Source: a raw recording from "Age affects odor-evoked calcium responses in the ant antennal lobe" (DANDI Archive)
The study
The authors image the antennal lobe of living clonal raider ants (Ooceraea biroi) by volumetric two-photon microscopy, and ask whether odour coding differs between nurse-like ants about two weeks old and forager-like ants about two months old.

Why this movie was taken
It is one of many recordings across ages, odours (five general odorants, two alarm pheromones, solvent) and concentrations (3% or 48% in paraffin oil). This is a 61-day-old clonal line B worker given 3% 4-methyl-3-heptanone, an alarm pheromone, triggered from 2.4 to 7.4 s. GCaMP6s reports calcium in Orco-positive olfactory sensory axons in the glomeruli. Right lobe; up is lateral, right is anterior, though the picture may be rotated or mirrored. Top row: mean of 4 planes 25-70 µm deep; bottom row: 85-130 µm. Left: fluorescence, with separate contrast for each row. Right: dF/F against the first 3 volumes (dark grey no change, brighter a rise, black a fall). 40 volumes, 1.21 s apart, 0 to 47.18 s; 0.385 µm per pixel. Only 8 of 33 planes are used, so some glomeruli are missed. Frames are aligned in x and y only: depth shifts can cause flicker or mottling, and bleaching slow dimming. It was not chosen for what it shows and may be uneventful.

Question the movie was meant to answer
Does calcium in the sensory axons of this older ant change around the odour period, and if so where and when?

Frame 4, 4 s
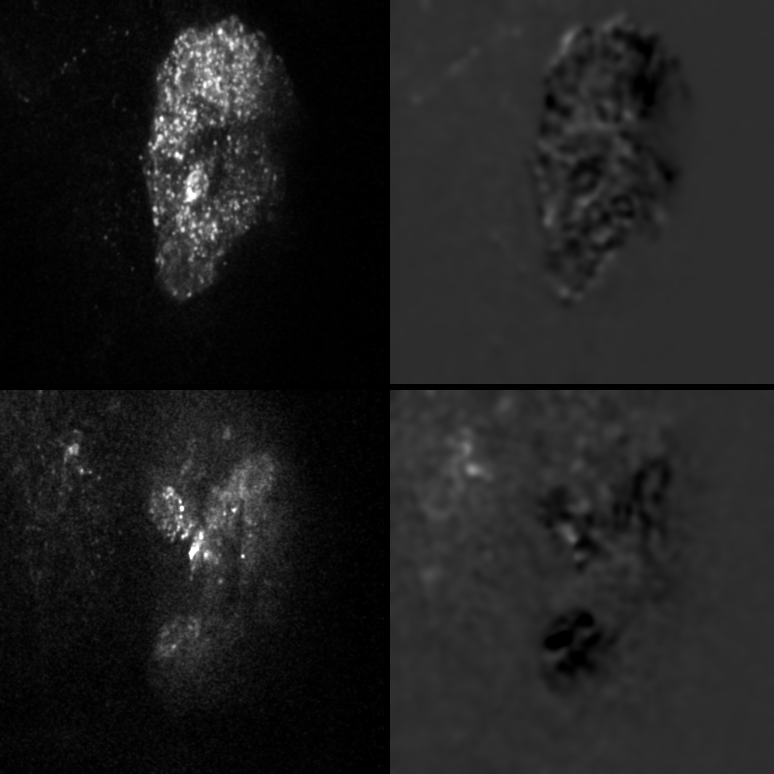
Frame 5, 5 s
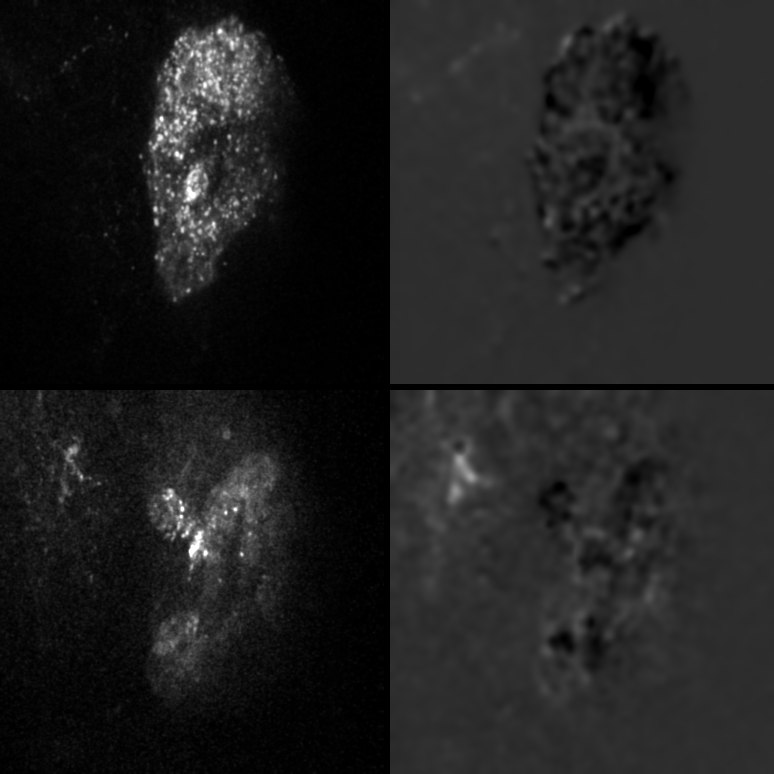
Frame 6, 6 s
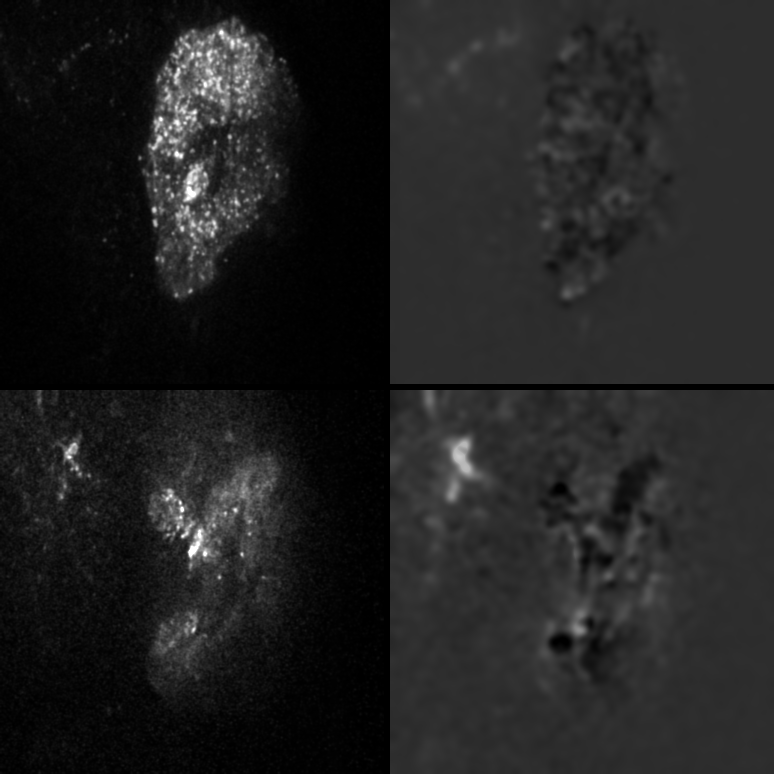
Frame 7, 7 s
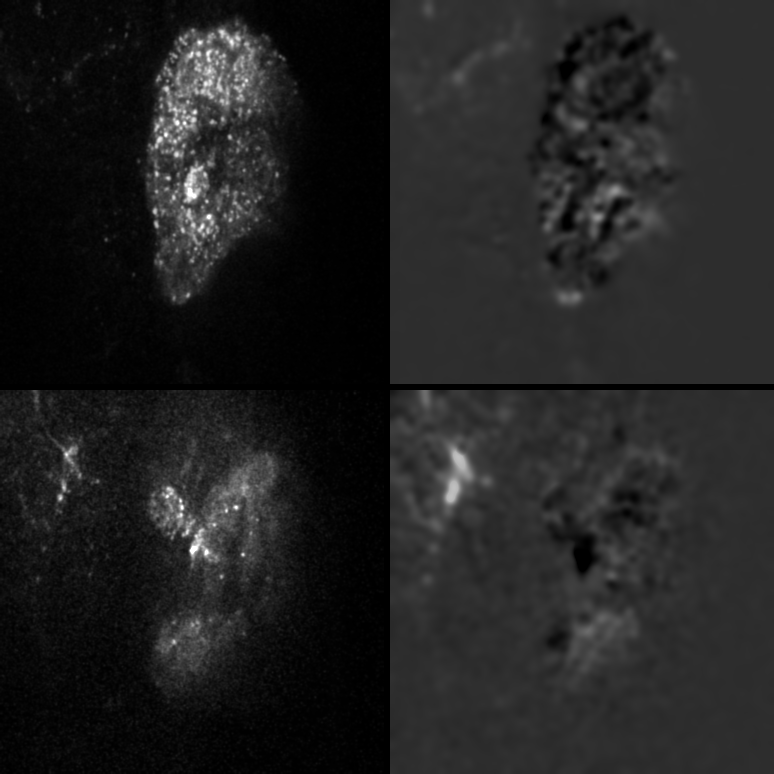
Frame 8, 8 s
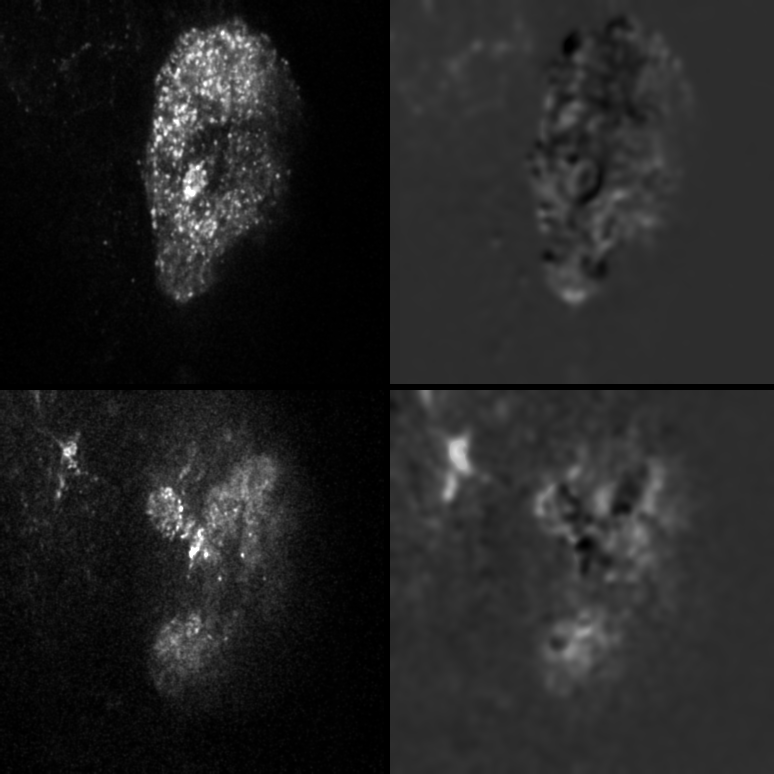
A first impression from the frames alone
A branched cell outside the glomeruli brightens during the odour and fades over about ten seconds. Seen: a small spot present before the odour develops branches from 4 s, reaches several times its early level by 7-8 s, and loses the branches stepwise by 17-19 s. The body stays in place, and the decline is smooth while the lobe jumps about. Established: olfactory sensory neuron somata lie in the antenna, so a body with branches inside the head is not expected for that class. Inference: an unexpected GCaMP-positive cell (central neuron, glia, haemocyte or tracheal cell) may respond to the puff, airflow, arousal or movement. My earlier notes say a similar rise occurs with isopropanol and only a weak one in the repeat pheromone trial, so it is not pheromone-specific. Local movement into the imaged planes is the main rival.

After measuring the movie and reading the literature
Branched structure brightens early in odour trial
In one ant, a small branched structure behind the brain's smell centre brightened several-fold around odour delivery in two of three trials, but not when the same pheromone was given again, and because the brain also shifted as the brightening began, its cause and the cell type remain untested.

The decisive tests, full 33-plane registration, blank trials and a calcium-insensitive marker, could not be run. What follows is what eight of 33 planes can support.

Behind the antennal lobe of this 61-day-old ant is a small bright spot. Around the odour trigger, branches light up from it, peak at 7.3 s and fade with a time constant near 3 s. The spot itself does not return to its early level. The same branch outline, carried unchanged into this ant's other trials, rises again with isopropanol and stays flat in a second presentation of the same pheromone. So the event occurred in two of three trials of one ant, and in one of two pheromone trials. The earlier note of a weak rise in the repeat is not supported.

Is it calcium or movement? The evidence is divided. Against calcium, the lobe shifted in the very frame the branches appeared in both responding trials, and hardly at all in the third. Fine puncta are lost early in all three. An excess of gains over losses, which I first took as strong evidence, also appears in one window of the non-responding trial. For calcium, the lobe's appearance predicts less than half of the peak signal; later frames with the most similar lobe lack the branches; and several processes rise gradually and decay smoothly together. I put real calcium at about 75%. Sparse plane sampling and averaging of four planes could produce such an appearance by local, non-rigid movement, and the x-y alignment does not correct depth.

The coincident shift has a second reading: the ant became aroused or moved, and these processes were active with it. Airflow, odour and spontaneous activity remain possible. I looked for a lead over the sensory axons and withdraw it: a less biased test gave mixed glomerular onsets, including one deep tile that starts as early as the branches.

Identity is open. Antennal sensory somata lie outside the brain (established knowledge), so a labelled body here is unexpected; yet at 2.3-3.5 um wide it could be a varicosity, a small soma or a non-neuronal cell. Two of three other ants show similar spots; one has a weaker web rise, one a marginal one, and the third nothing. That does not establish recurrence.

The nearest paper opened is a preprint showing off-target label in larvae of this line. The source paper calls the label OSN-specific and measures only the lobe. What may be new is trial-linked brightening of such a structure in an adult, but the paper introducing the line was unreadable. This is best treated as a lead for reanalysis of the full stacks and a caution about label outside the glomeruli.

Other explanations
1) Local depth movement bringing constant-brightness branches into the sampled planes (about 0.22). For: 8 of 33 planes only; lobe shift at the onset frame in both positive trials and hardly in the negative one; early loss of puncta. Against: lobe state underpredicts about two-fold; late frames with the most similar lobe do not bring branches back, 18-31 against 70-110; the smooth decay is not matched by the puncta returning in the isopropanol trial. Non-rigid local movement is not excluded.
2) Given real calcium, arousal, motor or spontaneous activity (about 0.45). For: brain movement at onset; fails on repeat. Against: same onset frame twice.
3) Given real calcium, airflow or valve cue (about 0.25). For: two different odours. Against: 1 of 3 trials negative; total airflow is meant to be constant; not tested.
4) Given real calcium, odour response (about 0.3). For: 2 odour trials; onset after the trigger; trial order unknown, so habituation or a depth offset could hide the third. Against: 1 of 2 pheromone trials negative; also isopropanol.
5) Identity as glia, haemocyte or tracheal cell rather than neuron (about 0.3). For: small body and short branches. Against: long thin fibre co-active; not tested.
6) Bleaching or display scaling: cannot make a local rise; saturation affects only the body.

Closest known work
Nearest: PMC13692247 (opened in passages; preprint). In larvae, the Orco-GCaMP6s line shows off-target label (labrum; one maxillary neuron) and palp/labial fibres entering the deutocerebral region. Same: unexpected label in this line. Differs: larva, anatomy. What is left as new: a trial-linked brightness change in such a structure in an adult, 2 of 3 trials in 1 ant.
PMC5063964 (opened in passages): mosquito Orco-QF2 also labels labellar axons in the SEZ. Same: Orco fibres beyond the lobe. Differs: species, no activity.
PMC8691435 (opened in passages): clean air activates bee glomeruli. Same: mechanical drive is possible. Differs: glomeruli, not outside them.
PMC11265976 (opened): same dataset, glomeruli only.
PMC13733831: only a 2,027-character summary, no match.
Hart et al. 2023, which introduced the line, could not be read (PMC10334690) and may already show these cells.

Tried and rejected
Alignment borders as a readout of applied shifts: none visible. Largest dF/F pixels as glomerular onset: dominated by depth jumps. Smoothness-ranked onset: biased to late starters, withdrawn, replaced by tiles selected on frames 4-14 with selection and readout on different pixel rows; mixed result. Over-wide first mask tightened. Gained/lost area as a motion test: also asymmetric in a window of the non-responding trial, so given little weight. First script failed on import.

